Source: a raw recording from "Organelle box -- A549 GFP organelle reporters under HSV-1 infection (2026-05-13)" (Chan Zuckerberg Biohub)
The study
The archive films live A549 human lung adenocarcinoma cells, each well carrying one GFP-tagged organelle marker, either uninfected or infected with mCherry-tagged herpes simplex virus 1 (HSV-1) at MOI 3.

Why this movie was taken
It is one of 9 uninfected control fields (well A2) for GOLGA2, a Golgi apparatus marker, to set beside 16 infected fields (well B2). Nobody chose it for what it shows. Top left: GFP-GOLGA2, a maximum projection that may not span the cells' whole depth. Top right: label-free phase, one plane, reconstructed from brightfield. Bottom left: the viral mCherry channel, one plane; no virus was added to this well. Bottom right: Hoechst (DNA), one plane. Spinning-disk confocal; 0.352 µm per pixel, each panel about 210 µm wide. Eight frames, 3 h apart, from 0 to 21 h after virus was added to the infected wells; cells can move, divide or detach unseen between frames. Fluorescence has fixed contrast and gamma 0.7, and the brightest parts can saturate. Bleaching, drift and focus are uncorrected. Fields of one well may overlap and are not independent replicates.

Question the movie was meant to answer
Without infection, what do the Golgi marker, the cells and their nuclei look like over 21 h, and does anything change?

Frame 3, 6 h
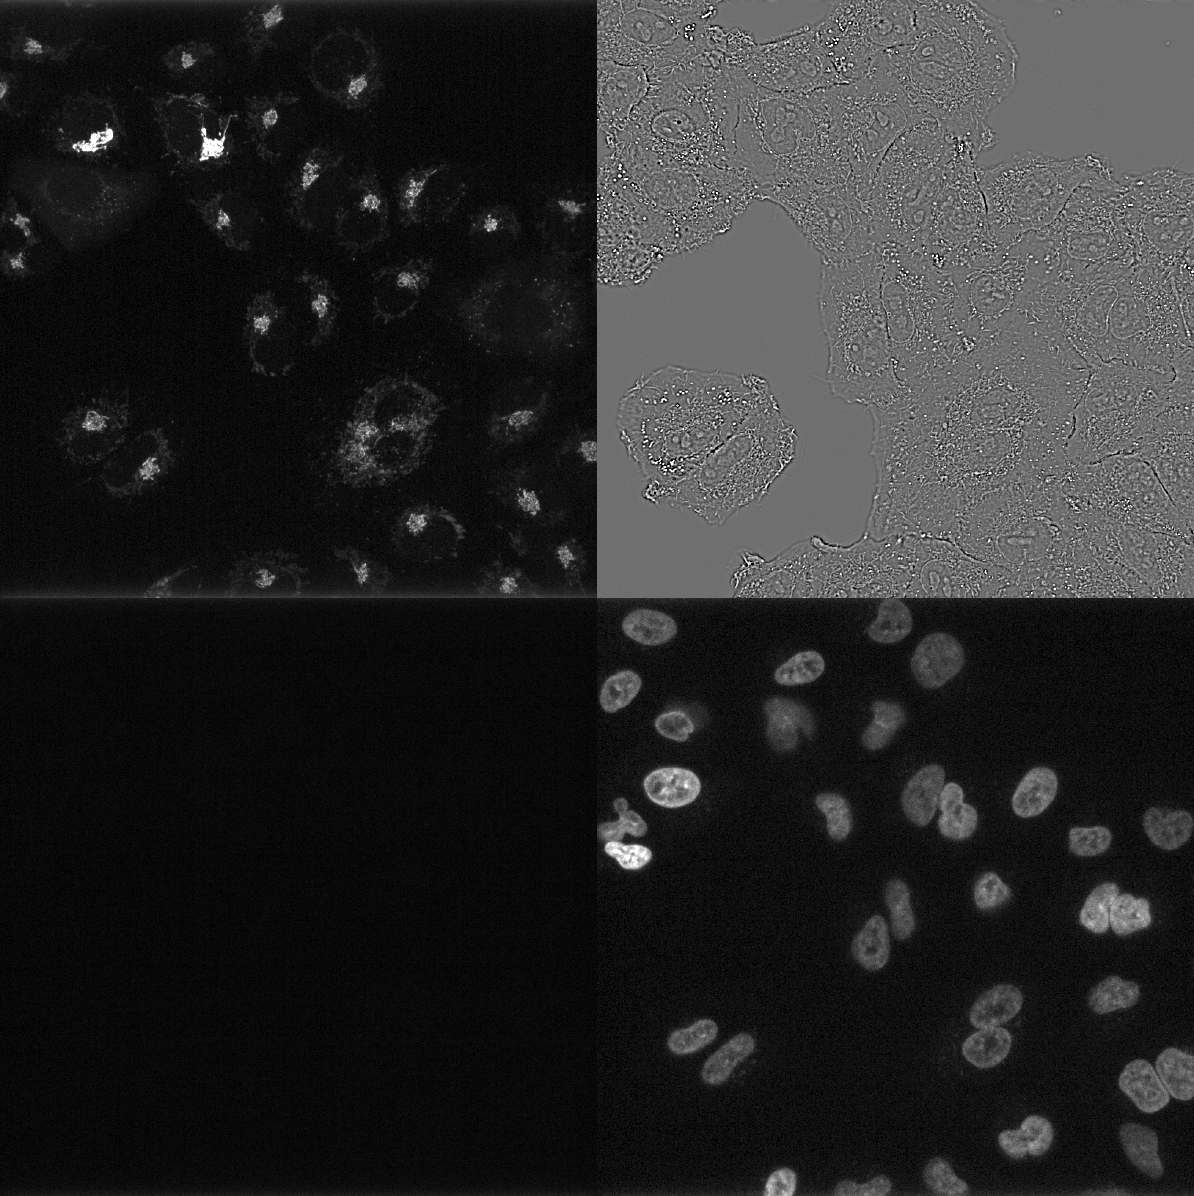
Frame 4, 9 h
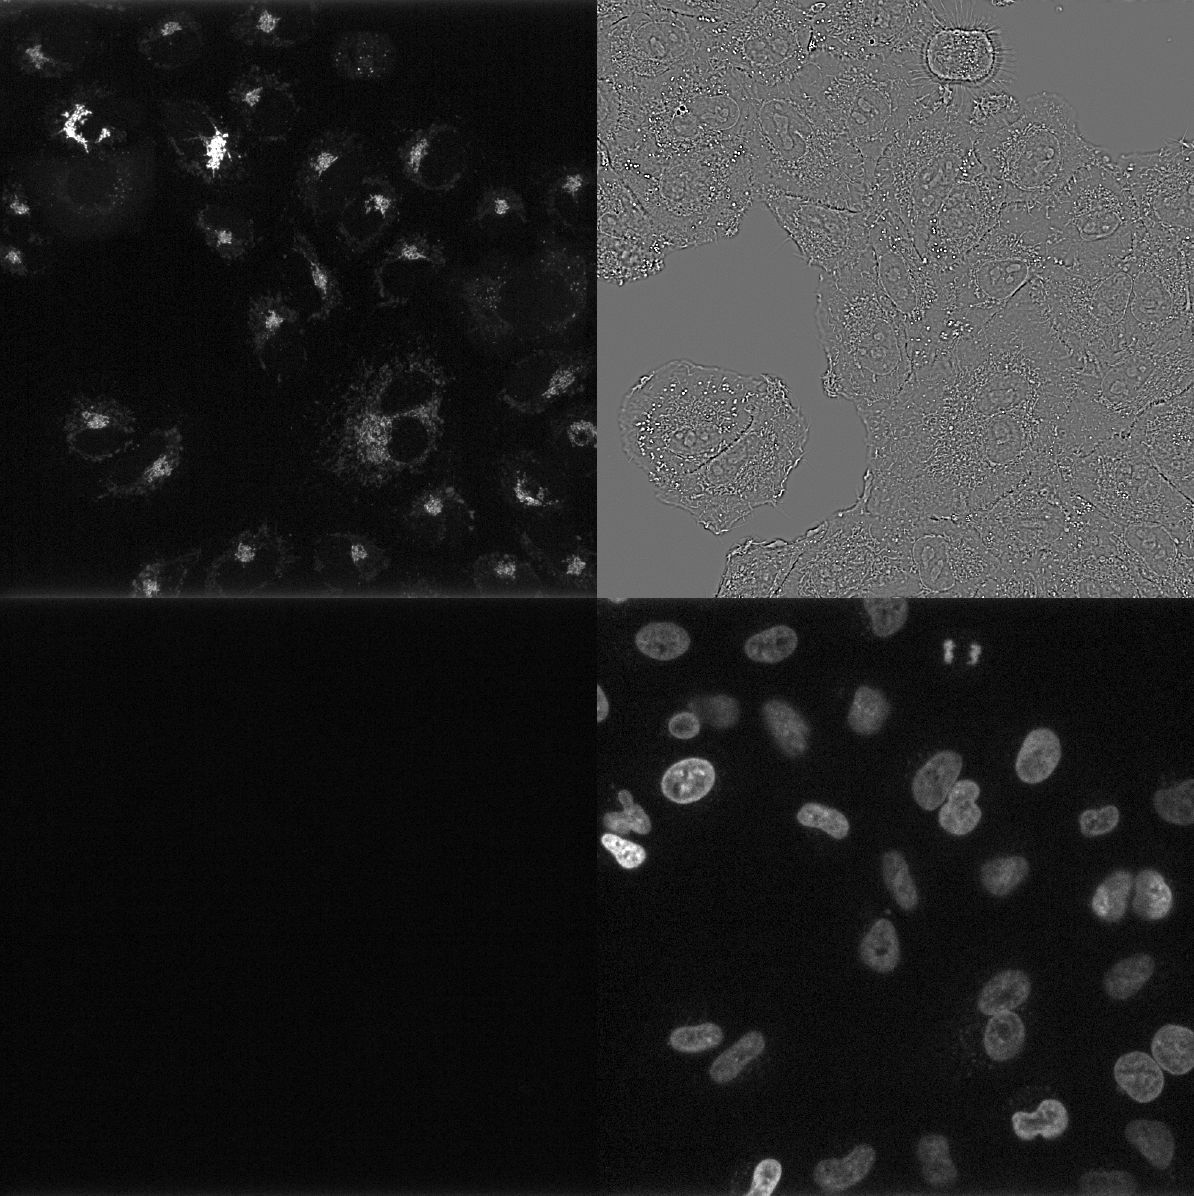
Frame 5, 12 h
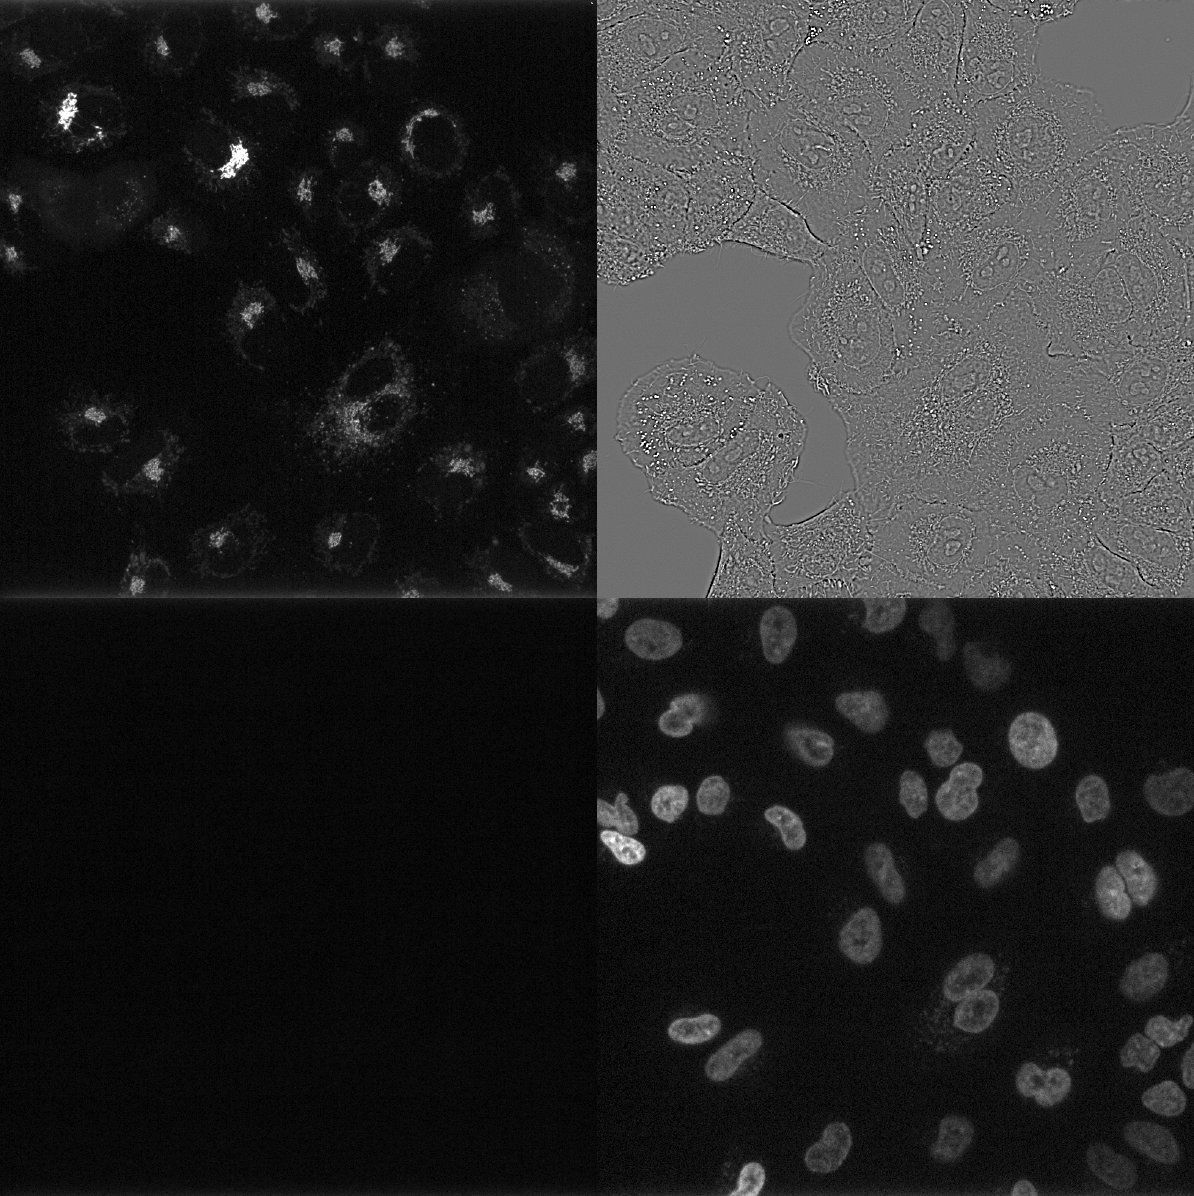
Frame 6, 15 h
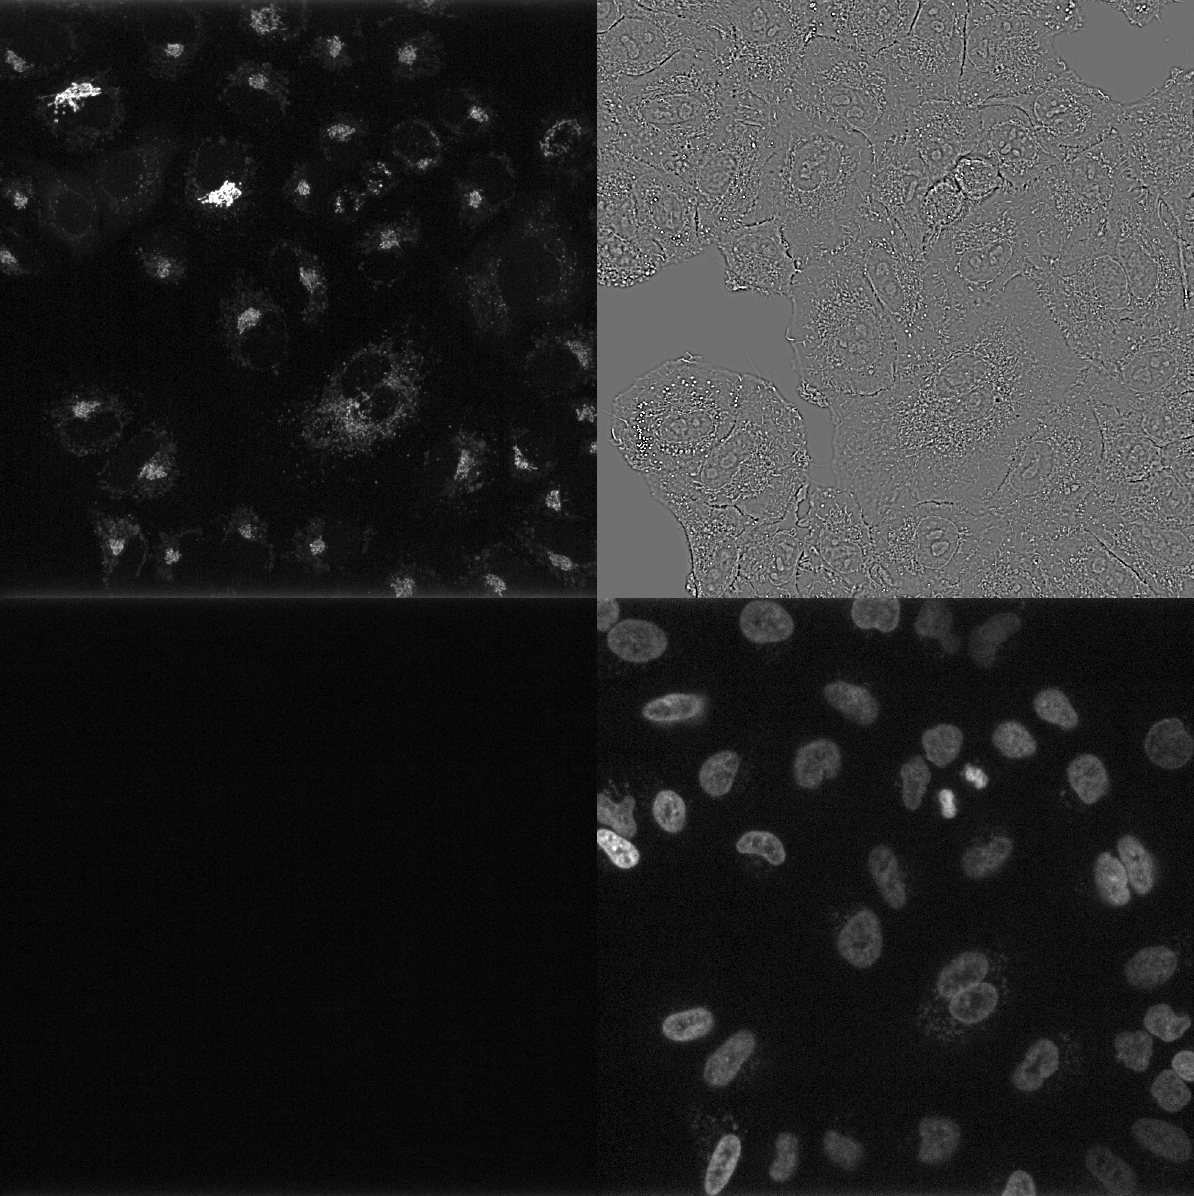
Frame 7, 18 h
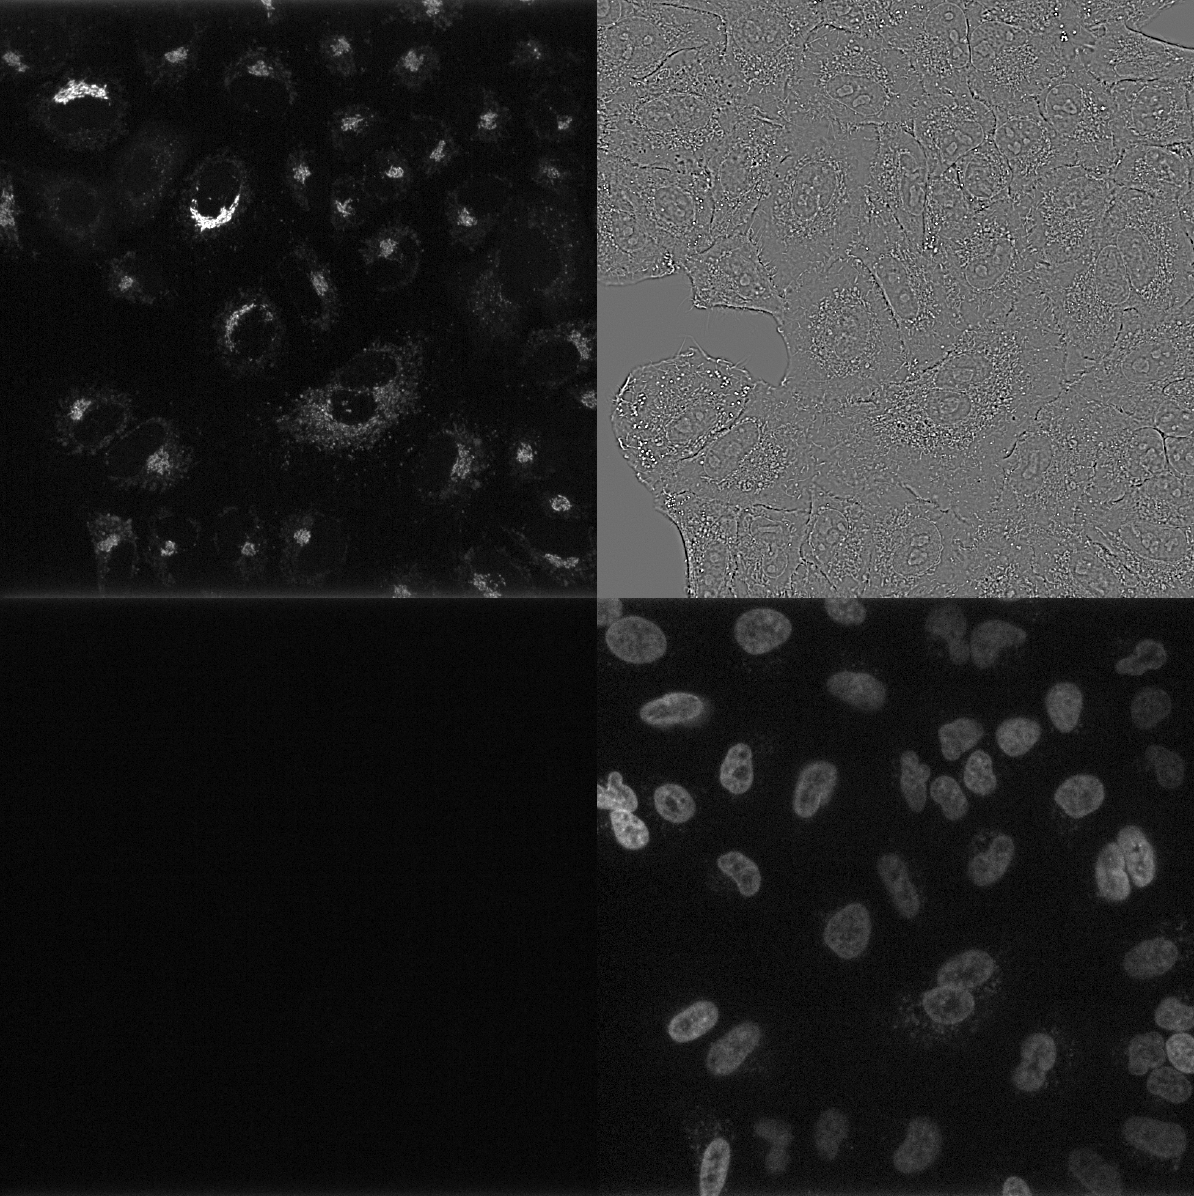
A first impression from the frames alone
Hoechst-positive cytoplasmic puncta build up, first and most strongly in the binucleate cell. Seen: puncta are almost absent at 3 h, faint at 6 h, plain by 9 to 12 h and then steady around the binucleate nuclei, mostly on one side. By 18 to 21 h weaker puncta surround other nuclei, including at the upper margin. This happens without virus. Known: Hoechst is a weak base that can be held in acidic organelles, and it also binds mitochondrial DNA. Inference: the puncta could be dye in lysosomes, mitochondrial nucleoids, or cytosolic DNA. The early lead of one cell suggests a cell state, not uniform dye chemistry. In infected wells such puncta could be mistaken for a viral or DNA-sensing effect.

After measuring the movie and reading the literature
Blue specks gather beside nuclei in uninfected cells
Over 21 hours, faint specks appear around the nuclei of many uninfected cells in the DNA-dye channel, in all four fields of the one well checked; what they are is untested, but dye or natural glow in the cells' acidic recycling compartments fits better than virus or stray DNA.

Not tested, and not testable here: what the specks are. No organelle or DNA marker other than the Golgi one, no undyed well and no Hoechst stack is available.

Seen. The Hoechst panel gains faint cytoplasmic specks over 21 h without virus, from 8 to 72 in this field. Over four uninfected fields of one well, cells with three or more specks go from 1 of 94 at 0 h to 49 of 140 at 21 h; the inverted-image control stays at 1 of 94 and 1 of 140. Specks of average brightness would have been detected in every frame. Fainter ones would not, so the rise may be brightening rather than new bodies. The 3 h frame is a little soft and overstates the blank there; 0 h is sharp and nearly blank, 21 h the softest and fullest. Specks lying outside the plane at 0 h cannot be excluded.

The binucleate cell leads its field at 6, 9 and 12 h, but it is one cell, and a mononuclear cell passes it from 15 h. A special cell state is therefore not shown.

A clue to identity. The virus-free red channel is slightly brighter at the specks, in that frame only, in 4 of 4 fields (0.4-0.8 grey levels, 1,068 specks), and in the binucleate cell alone (77 specks). Noise peaks in the background do not pass this test. Nuclei, much brighter in blue, show no red excess. DNA-bound Hoechst by itself would not give this. Against that, only 4-9% of single specks are plainly red, so a minority of red bodies may carry the average.

Inferred. Lysosome-like bodies fit best, about 65%. The blue could be trapped Hoechst, a weak base reported 20-fold brighter at pH 4.5, or natural glow. Literature cuts both ways: membrane-bound Hoechst is dimmer at acid pH, and lipofuscin-like glow in one study was absent at 405 nm. Mitochondrial DNA (about 15%) and contamination (about 6%) remain open; one field shows late specks away from scored nuclei.

The record does not mention this and has no paper. The nearest opened work, PMC4246133, gives a possible dye mechanism, not this time course. The use of the result is a caution: in this well, cytoplasmic Hoechst specks appear without virus, so late specks alone are not evidence of viral DNA. Specks that sit on LAMP1 and vanish without dye would mean trapped Hoechst; specks that persist undyed would mean autofluorescence.

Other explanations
1. Mitochondrial nucleoids: about 15%. For: size, spread; live DNA dyes label them (PMC6143240). Against: DNA-bound Hoechst has no red excess, though a nucleoid majority mixed with a few red bodies is not excluded; rise while nuclear dye halves.
2. Mycoplasma or other contaminant: about 6%. For: increase with time, both wells, and in one field (other2) peaks beyond 45 px from scored nuclei reach 5.2 and 8.5 per 10,000 px at 18-21 h, mostly a patch at the left edge whose nucleus is probably out of view (inference). Against: 0.0-0.1 per 10,000 px away from cells through 12 h in all four uninfected fields; perinuclear, one-sided. No contamination test is in the record.
3. Cytosolic DNA or micronuclei: about 3%. Many tiny specks, unlike the few bright bodies seen in a check. Not tested with DNase or antibody.
4. Focus, cell flattening or drift as sole cause: about 8%. Hoechst is one plane and no Hoechst stack is available, so specks out of plane at 0 h remain possible. Sharp 0 h and softest 21 h argue against.
5. GFP bleed-through: about 3%. For: GFP excess at specks in the same frame and not three frames earlier in 3 of 4 fields (main 3.6±0.9 against 1.0±0.8). Against: other3 shows no difference (1.7±1.0 against 1.9±0.9); bright Golgi are absent from the Hoechst panel; correlation in the binucleate cell is weak, 0.01-0.24.
6. Binucleate state as cause: untested, n = 1, and one mononuclear cell overtakes it. Binucleate cells were not counted across fields.
Dye load: speck density against nuclear brightness is weakly positive in 25 of 32 uninfected frames, but only 5 reach 0.25 and one has p below 0.05; it weakly favours dye over autofluorescence, or reflects halo.

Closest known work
Nearest: PMC4246133 (opened), protonation and photoconversion of Hoechst 33258, yield stated as 20-fold higher at pH 4.5. Same dye family and a possible mechanism; differs in using fixed cells and solutions, no organelle time course.
PMC7674423 (opened): Hoechst 33342 as protonatable base in bacteria and liposomes; dimmer in membranes at acid pH, which cuts against simple trapping.
PMC6756094 (opened): lysosomal trapping of palbociclib; same kind of process, other molecule, plateau in about 3 h in senescent cells, faster than here.
PMC10624656 (opened): lipofuscin-like lysosomal glow at 488, 561 and 638 nm but not 405 nm; fits the red, not the blue.
PMC6143240 (opened): live DNA-dye labelling of nucleoids. PMC6952905 (opened): Hoechst/DAPI mycoplasma detection.
PMC11468280 and PMC10906819 (opened in passages): days-long Hoechst 33342 imaging; no cytoplasmic specks in the passages read. PMC6123973 (opened): no matching term.
Left as new: only the time course of these specks in uninfected A549 and its weak red companion signal. Only openly licensed literature was searched.

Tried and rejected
Whole-region Hoechst-mCherry correlation: rejected, because empty background gives 0.07 both within and between frames, fixed pattern; replaced by same-frame against other-frame red at specks, with noise peaks as control. My earlier phrase 'in most cells' was rejected: 49 of 140 cells have 3 or more specks at 21 h. My earlier statement on nuclear brightness was wrong and is corrected in the rivals. GFP colocalisation by shift: weak, and GFP is a projection while Hoechst is one plane. Variance far from nuclei: contaminated by dim nuclei, not used. Infected against uninfected: not used. Processing: frames are reduced, gamma 0.7, 8-bit and video-decoded. Gamma and reduction can hide or reveal faint specks but are identical in all frames, and injection shows equal sensitivity. Hoechst is not projected; only GFP is.

